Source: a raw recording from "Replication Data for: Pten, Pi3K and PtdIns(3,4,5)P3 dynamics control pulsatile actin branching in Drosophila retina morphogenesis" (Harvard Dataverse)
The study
The authors film living Drosophila retinas (pupal, inferred; exact age not recorded) with reporters of junctions, F-actin, myosin II, Abi, PIP3, Rac1, Pi3K and Pten. Wild-type eyes are compared with eyes in which Pten, Pi3K or Rac genes are altered. Pi3K makes the lipid PIP3 and Pten removes it. In general, each ommatidium shows four cone cells inside two primary pigment cells, surrounded by lattice cells and bristles.

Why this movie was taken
It is one of three listed wild-type recordings with this marker pair, which follow Pten and F-actin together. It is a face-on confocal view of one eye. Green: GFP::Pten2; magenta: Lifeact::Ruby (F-actin), both GMR-driven; overlap is white. There are 60 frames about 60 s apart, 0 to 59.0 min; stated scale 0.133 µm per pixel. No stimulus is recorded. The authors aligned, smoothed and projected the stacks; this file is the pixelwise maximum of two projections, apparently from different depths, so depth is lost. Contrast is fixed within the movie, but brightness cannot be compared between movies. Dark edges, changes in visible area and fading may reflect eye curvature, focus drift or bleaching; sudden whole-field shifts are probably stage, focus or animal movement.

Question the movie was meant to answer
Where are Pten and F-actin found in the wild-type retina, and do their levels or distributions change over about an hour, alone or in relation to each other?

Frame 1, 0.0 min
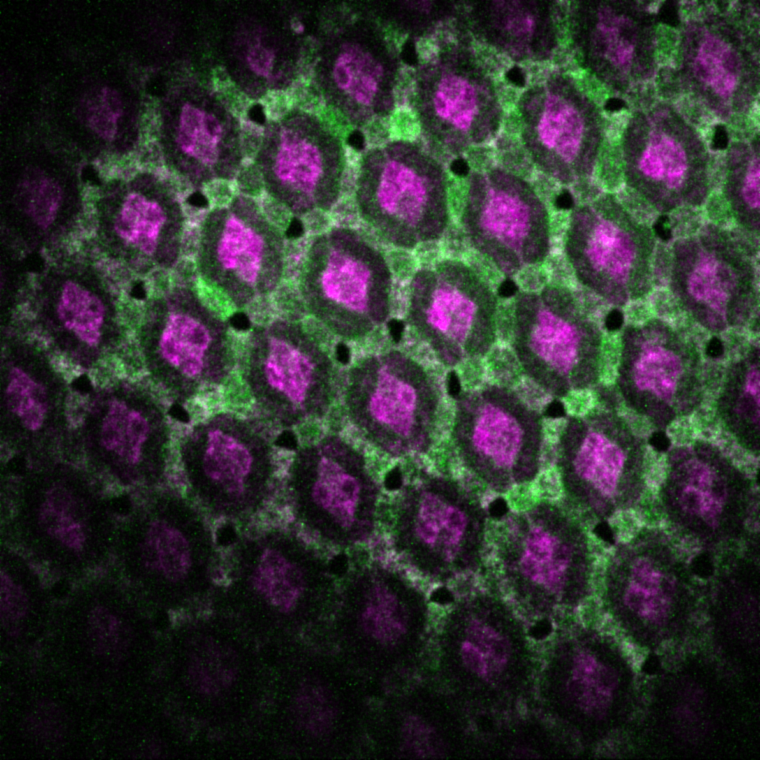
This is a living fly retina, a near-hexagonal epithelium of repeated ommatidia. In each unit, a compact core of cone cells sits inside two curved primary pigment cells, and narrow lattice cells, shared between neighbours, fill the spaces along the edges and at the corners. Bristle groups occupy alternate corners and appear here as dark gaps with almost no reporter.

Pi3K makes the membrane lipid PIP3, and Pten converts it back to PIP2. In many cells PIP3 promotes Rac activity, which drives branched actin assembly through the WAVE complex containing Abi. In other work on this epithelium, lattice cells expand and contract their apical contacts over minutes through actin protrusion and myosin contraction. The movie asks whether Pten changes in step with F-actin during such activity.

The lattice is mostly one cell wide, so the tissue is past most cell sorting, but pruning may be unfinished: a few sides seem to hold two lattice cells end to end, one wedged against a bristle, as above centre. In other work about a third of lattice cells are removed by apoptosis, leaving one per side [PMC1950886]. Lifeact is strongest in the cone-cell core, while GFP::Pten is enriched in lattice cells and weak in primary pigment cells. Neighbouring lattice cells differ in Pten signal, through recruitment, transgene expression or the depth sampled. Both reporters are GMR-driven and depths are merged, so the pattern does not establish endogenous abundance or membrane localisation.

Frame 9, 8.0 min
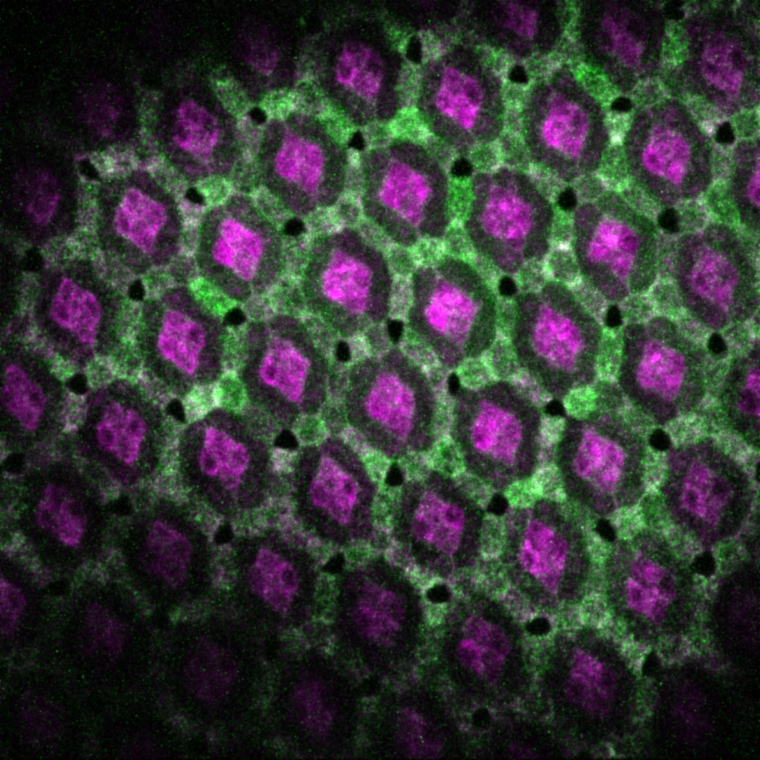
Lattice cells are adjusting their apical shapes while the ommatidial array holds its order. Above centre, a small cell rich in both reporters, wedged between a bristle and a longer edge cell, is drawing in: its bright profile, about 2 µm long at the start, retreats toward the bristle while the edge cell extends behind it. It could be contracting briefly, or be a surplus lattice cell losing its apical surface.

In the upper right, one Pten-rich edge cell goes from a long strip to a shorter, roughly triangular profile, and the cell between it and the bristle ends up bright for both reporters. One ommatidium further in, a compact patch of Lifeact and GFP::Pten where two lattice cells meet brightens by 2–3 min and is still there at 8 min. This patch probably marks a contact drawing in, but there is no myosin marker here, and folded or crowded membrane could also brighten both signals at once, so the order of recruitment is unresolved.

Several lattice cells that began Pten-rich remain so, including the bright edge cell left of centre. This favours lasting differences, perhaps in transgene expression, over brief recruitment as the source of much cell-to-cell variation. Cone-cell cores stay rich in F-actin.

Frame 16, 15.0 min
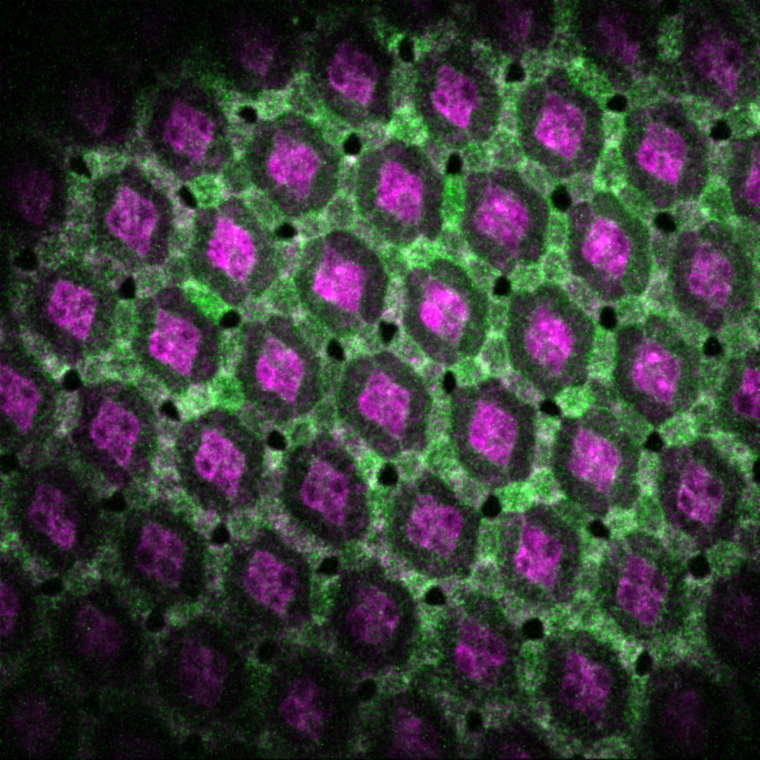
A small lattice cell above centre is losing its apical surface against a bristle. Rich in both reporters from the start, its profile shrinks from roughly 2 µm to about 1 µm, becomes an intense spot at 14 min, and is still there at 15 min, while the neighbouring edge cell extends toward the bristle. Lifeact climbs as the profile compacts, whereas GFP::Pten was already high and changes little. Steady one-way shrinkage suits elimination of a surplus lattice cell better than a pulse, although no death marker is present. Left of and below centre, a second bright profile under a bristle, nearly 3 µm long at 9 min, has begun to shorten too.

Elsewhere activity is reversible. The compact patch one ommatidium in from the upper right has dispersed by 14–15 min, and the bright stretch beside the neighbouring bristle has weakened, as expected of a transient contraction.

The Pten-rich edge cell left of centre keeps its strong GFP::Pten and does not narrow (about 2.5 to 2.8 µm wide). The one in the upper centre broadens, from about 2.0 to 2.7 µm. Neither cell's Lifeact rises to match its Pten. Pten therefore has a cell-specific level plus local enrichment shared with actin.

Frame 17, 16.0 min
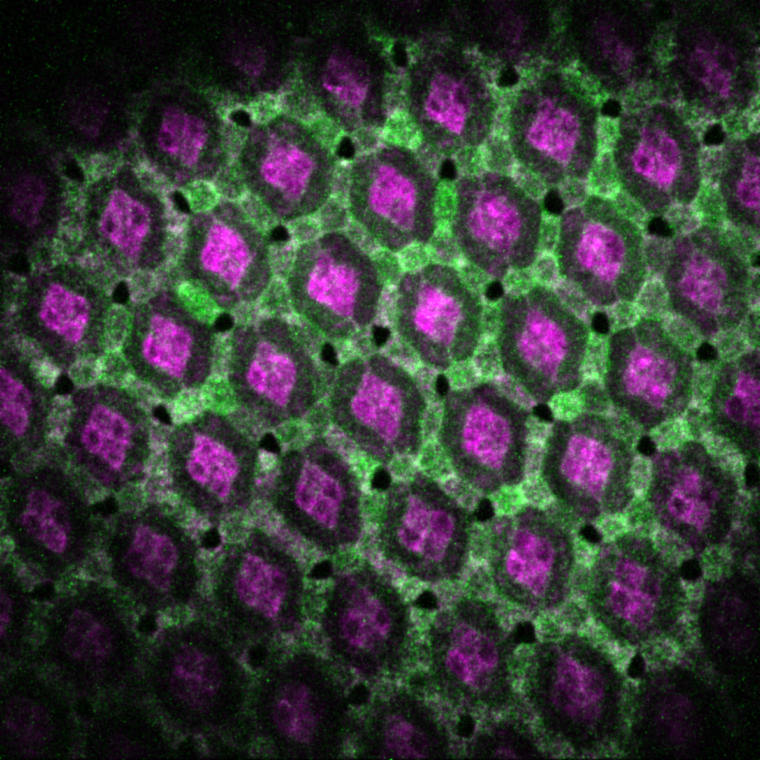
The lattice shows no clear change in organisation over this minute. The whole array steps sideways by about 1 µm, but lattice outlines become neither sharper nor hazier, so this is stage or animal movement in the plane with no evident change of depth.

Several small lattice cells have thin rims carrying both Lifeact and GFP::Pten, consistent with cortical actin along their contacts, while Pten also fills the area inside. In the Pten-rich edge cell left of centre, the signal spans the whole profile, so much of the fusion protein is probably cytoplasmic or spread over the apical surface rather than confined to junctions, though the merged depths cannot separate these. That cell keeps its high Pten through the step, again favouring a lasting difference between cells.

The shrinking cell above centre is still a compact spot of both reporters pressed against its bristle, and the larger bright profile beneath the bristle left of and below centre also persists. Both come through the movement unchanged, so neither is a product of focus.

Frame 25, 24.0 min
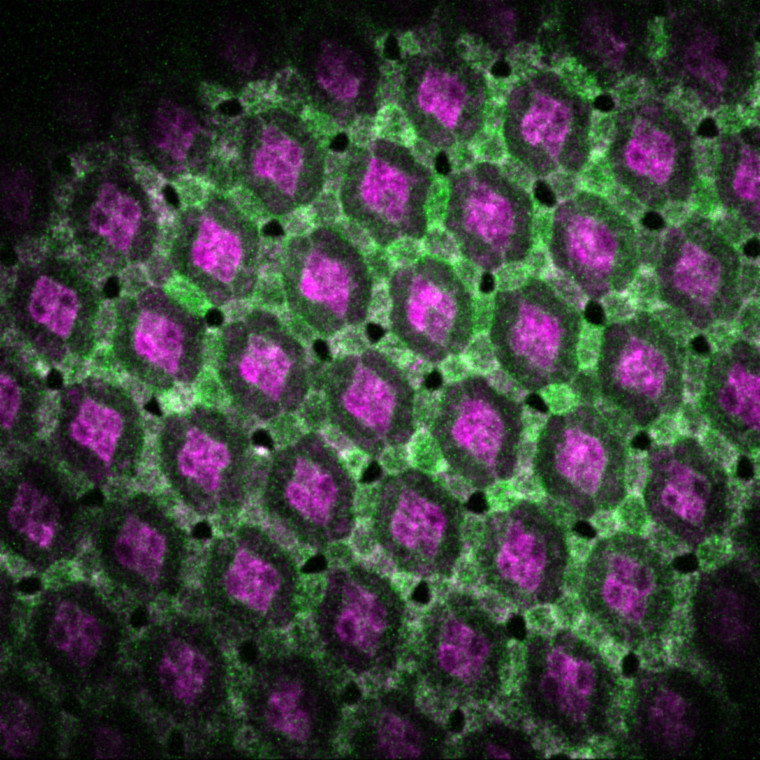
A second small lattice cell is losing its apical surface. Beneath the bristle left of and below centre, a profile rich in both reporters about 2.4 µm long at 15 min is about 1.7 µm at 18 min and an intense spot under 1 µm against the bristle by 23–24 min, while the neighbouring edge cell extends toward the bristle behind it. Lifeact rises mainly in the last minutes, as GFP::Pten holds steady. Above centre, the first such cell shrinks to a faint, Lifeact-richer remnant and is almost gone by 23–24 min, leaving the edge cell to meet the bristle. This local neighbour change suggests removal of surplus lattice cells. Late actin build-up also fits: in the pupal notum, extruding cells gain F-actin only in about the last 10 min [PMC9233712].

In the lattice between two ommatidia left of and above centre, Lifeact puncta appear at about 19–22 min, usually without matching GFP::Pten, and are largely gone by 24 min, so small actin assemblies need not carry extra Pten.

Right of centre, a Pten-filled edge cell brightens gradually without widening. The Pten-rich edge cell left of centre dims by roughly a tenth, so its high Pten is not a fixed level. Fading toward the upper-left margin affects cone cells too, so it is probably focus or curvature.

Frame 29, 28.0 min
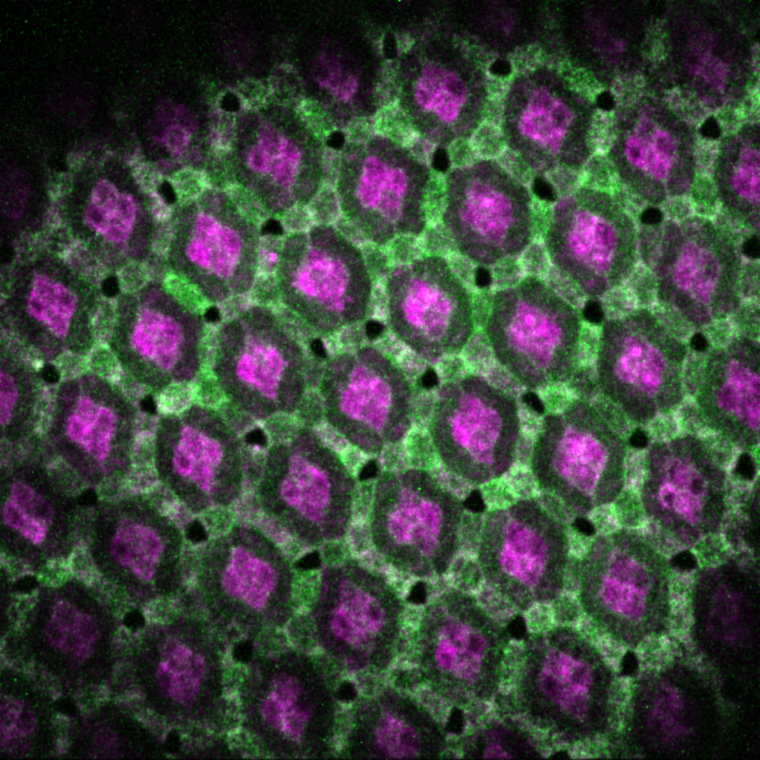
The lattice cells keep changing their apical widths locally. Just right of the central ommatidium, a Pten-rich edge cell pinches near the end that meets the corner cell: broad at 24 min, it has a narrow waist by about 26 min that persists to 28 min, so the pigment cells on either side come closer together. GFP::Pten remains visible in the waist without a matching Lifeact rise, and across the narrowing cell both signals fall. Contraction by the cell itself or expansion of its neighbours could cause it.

The intense joint spot beside the bristle left of and below centre weakens after 24 min but stays in place to 28 min, about 1 µm across. GFP::Pten and Lifeact both drop by roughly a fifth to a quarter, so neither clearly leaves first here. A lingering compact remnant is what a cell with almost no apical surface left would show. Above centre, where the first shrinking cell was, the edge cell now meets the bristle, a small permanent neighbour change within the fixed array.

Left of and above centre, Lifeact puncta reappear and one is distinct by 28 min, again without extra Pten. Local actin assembly and Pten enrichment can therefore be uncoupled.

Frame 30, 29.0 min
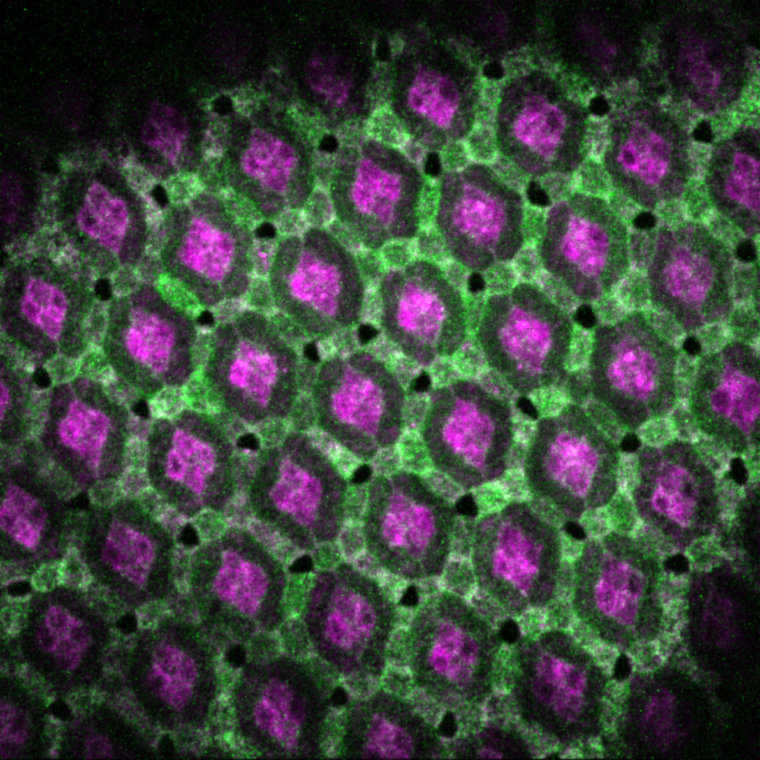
The lattice keeps its overall arrangement over this minute, and I see no clear new contraction. The whole array steps sideways by about 1.1 µm, as at 16 min, without lattice rims becoming crisper, so this is in-plane stage or animal movement rather than a change in the depth sampled.

The pinched edge cell right of the central ommatidium is still narrow at its waist, though the GFP::Pten there looks slightly weaker. Its narrowing therefore outlasts the movement and probably reflects the cell's real shape. The compact remnant beside the bristle left of and below centre also persists, with Lifeact and GFP::Pten now about equally bright, and Lifeact puncta remain in the cell left of and above centre.

The Pten-rich edge cell left of centre keeps its high, cell-wide GFP::Pten through the step, which supports a lasting difference between cells.

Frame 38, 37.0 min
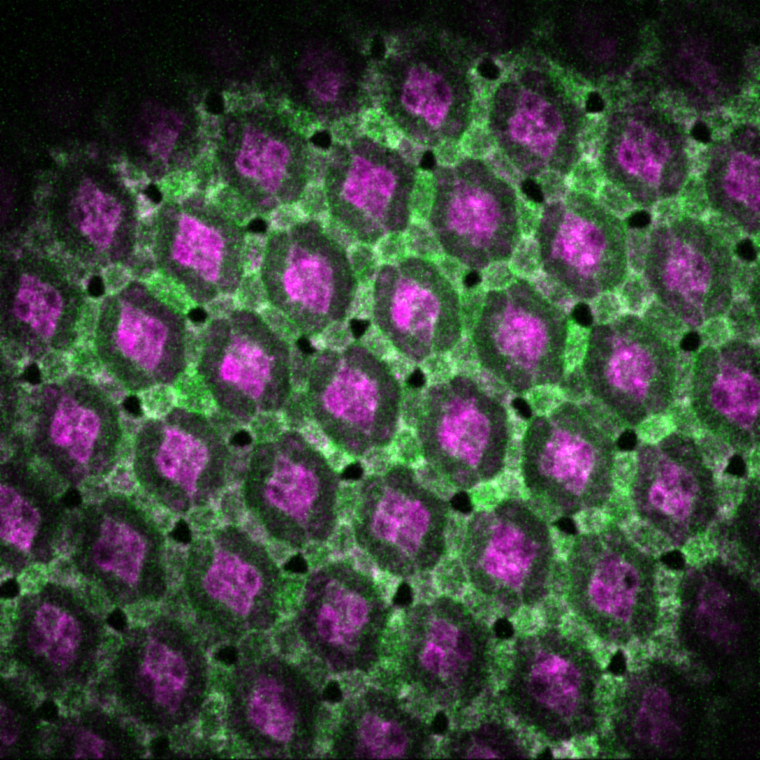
The lattice completes one cell loss and begins another. Beside the bristle left of and below centre, the small remnant persists from 30 to 35 min and then disappears at 36–37 min, leaving the edge cell in contact with the bristle. As it ends, its GFP::Pten falls relative to Lifeact, and at 35 min it is mostly Lifeact, so here actin outlasts Pten slightly. Beside another bristle, left of and slightly above centre, a further small profile rich in both reporters shortens from about 2.0 µm at 33 min to 1.6 µm by 36 min. Loss of surplus lattice cells remains the likeliest reading, although death itself is not reported.

Two ommatidia right of centre, the Pten-filled edge cell stays near 2.6 µm wide while its GFP::Pten rises slightly. The Pten-rich edge cell left of centre dims at about 33–36 min, though neighbouring cone cells stay bright. Opposite trends in two cells argue against bleaching alone, so 'lasting difference' should mean a high baseline, not a constant level. The edge cell right of the central ommatidium stays pinched, about 1.8 µm wide.

Lifeact puncta in the cell left of and above centre come and go through most of this interval, usually without matching Pten, suggesting repeated actin assembly that need not recruit extra Pten.

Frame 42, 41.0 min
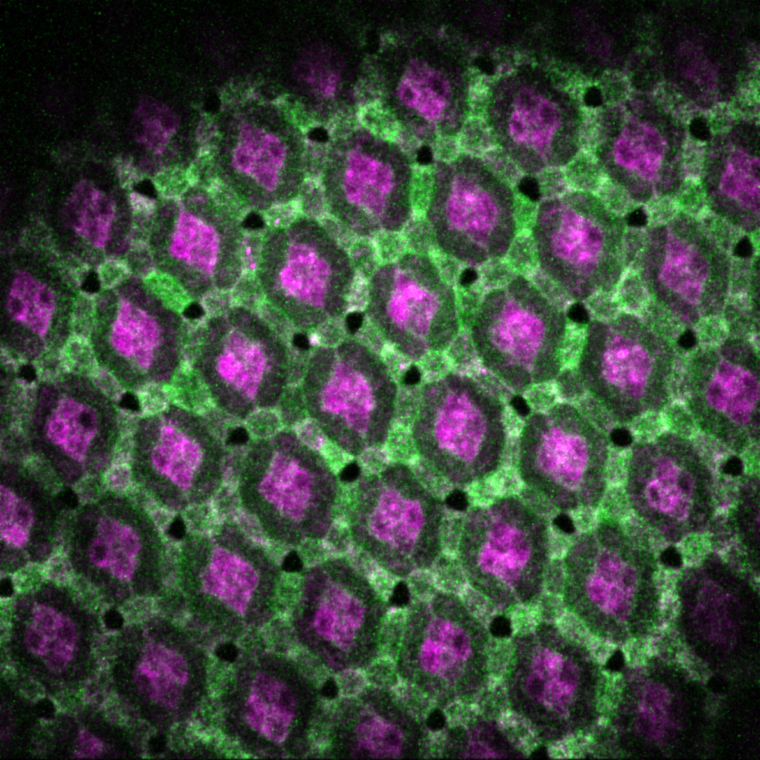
A third small lattice cell reaches its final compaction. Beside a bristle left of and slightly above centre, the profile that has been shortening becomes an intense spot about 1.3 µm long by 39 min and stays bright to 41 min, while the neighbouring lattice cell fills in behind it. Lifeact rises by about a third between 33 and 39 min, whereas GFP::Pten, already high, barely changes. The array hardly moves at 39 min, so this is not a focus effect. The same order as at the two earlier sites suggests that Pten fills these cells as they shrink and that F-actin concentrates late, which fits closing of a disappearing apical surface.

One cell row up, Lifeact puncta are present at 39 min. They occupy different positions along the cell at 40 min and form a short row by 41 min, mostly without matching GFP::Pten. They may be new assemblies or moving ones, perhaps endocytic or cortical; one-minute sampling cannot tell.

The Pten-rich edge cell left of centre, which dimmed from about 33 min, is bright again by 39–41 min. This reversal rules out bleaching as the sole cause of its dimming and supports a high but fluctuating Pten signal.

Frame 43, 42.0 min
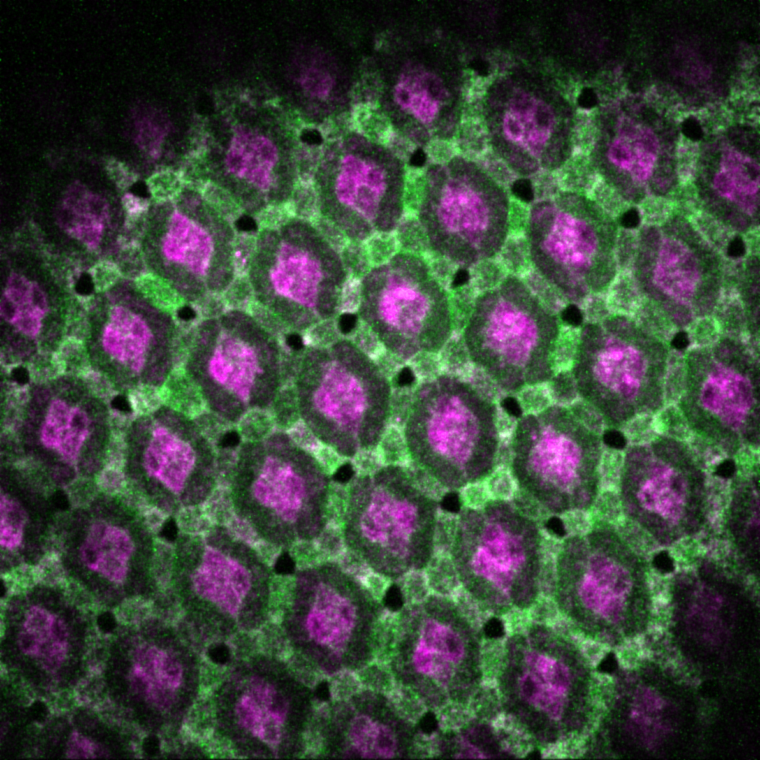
The lattice keeps its overall arrangement over this minute. The array steps sideways by about 1 µm as a unit, as at 16 and 29 min, with no change in the crispness of lattice outlines, so there is no sign that a different depth has come into view.

The joint spot beside the bristle left of centre remains bright for both reporters and is slightly shorter, about 1.2 µm. The small cell there is still closing its apical surface rather than ending a brief pulse. One cell row up, Lifeact puncta are still present, though weaker than at 41 min.

The Pten-rich edge cells left and right of centre stay bright, so high cell-wide Pten is a steadier feature than the small actin assemblies.

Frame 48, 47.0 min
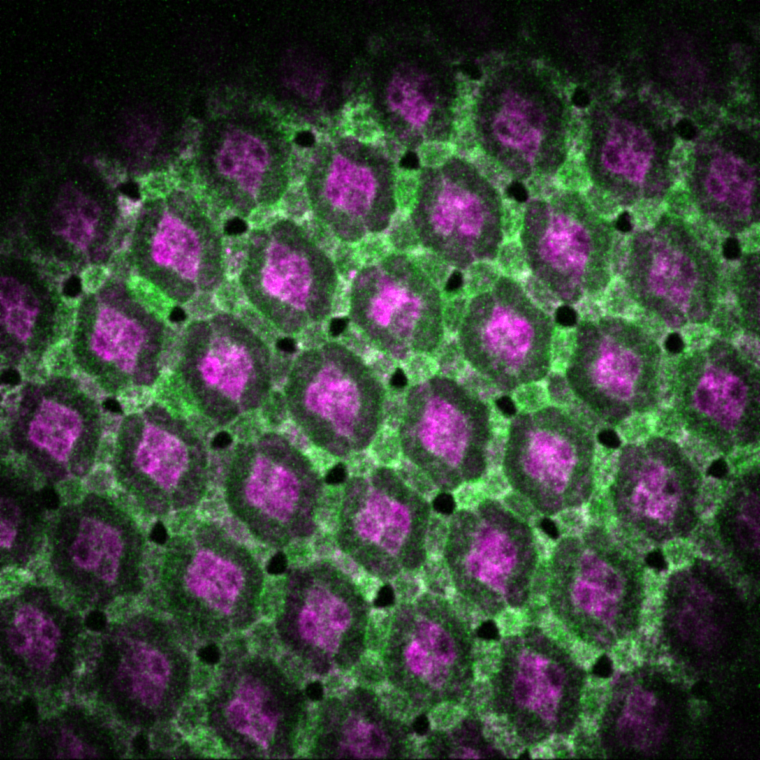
The small cell beside the bristle left of centre is nearly gone from the surface. Its joint spot lasts through 43 min, is under 1 µm by 45 min and is a tiny dot at 46–47 min, as the neighbouring lattice cell closes up to the bristle. Lifeact and GFP::Pten fade together from their peak, so this example does not show which leaves first. Three such bristle-side profiles have now followed the same one-way course, which supports staggered removal of surplus lattice cells.

The larger Pten-rich cells change little. The edge cell left of centre stays about 3.1–3.2 µm wide, the Pten-filled cell right of centre about 2.6 µm, and the cell below the left one becomes a slightly longer, more slanted triangle. The pinched edge cell right of the central ommatidium starts to widen, from about 1.8 to 2.1 µm. The array steps about 0.6 µm at 46 min.

The Lifeact puncta one row up continue at 43–46 min. Another, at the tip of the edge cell left of the central ommatidium, is distinct from 43 to 47 min, again without matching Pten, suggesting some actin assemblies persist for minutes.

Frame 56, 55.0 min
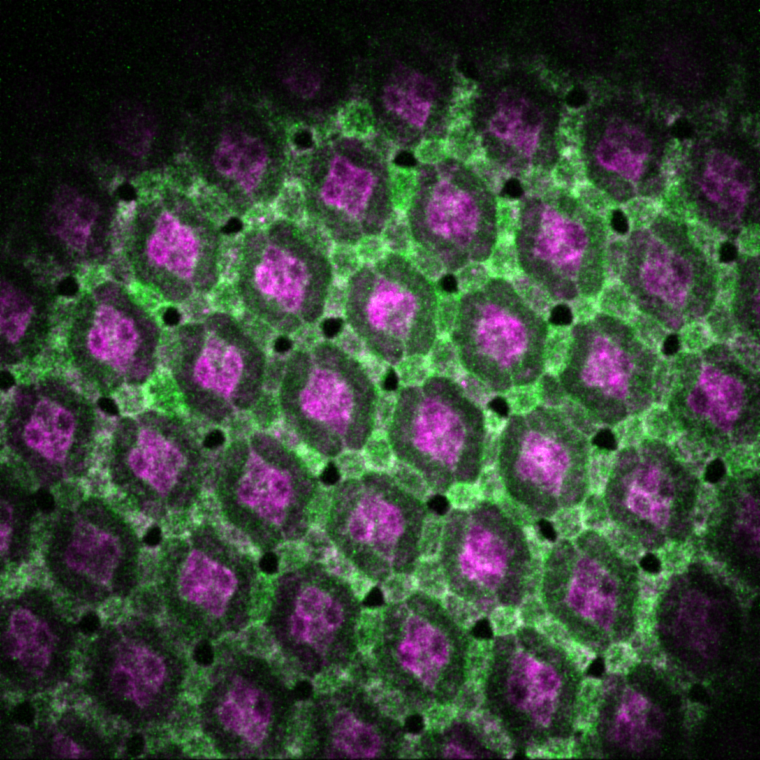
The lattice finishes another local rearrangement: beside the bristle left of centre, the last remnant of the small shrinking cell disappears by about 50 min, and the adjoining lattice cell now meets the bristle directly. The ommatidial array itself is unchanged.

Two neighbouring Pten-rich lattice cells reshape differently. The edge cell left of centre keeps its width of about 3.1 µm but tapers at the end away from its bristle by 54–55 min. The cell below it, elongated and slanted until about 51 min, is a compact triangle by 52–54 min. Both stay high in GFP::Pten without a cell-wide Lifeact rise, so bulk Pten content does not set the direction of shape change. Mechanical exchange across the shared lattice is possible, but no force or myosin is measured. The edge cell right of the central ommatidium has widened back to about 2.3 µm, and both its reporters have risen with it, so its narrowing was reversible.

Near the upper-left margin, a patch rich in both reporters beside a bristle is still clear at 54–55 min, though the margin around it is fading with focus or curvature. It may be another bristle-side cell drawing in. The Lifeact punctum left of the central ommatidium is no longer distinct.

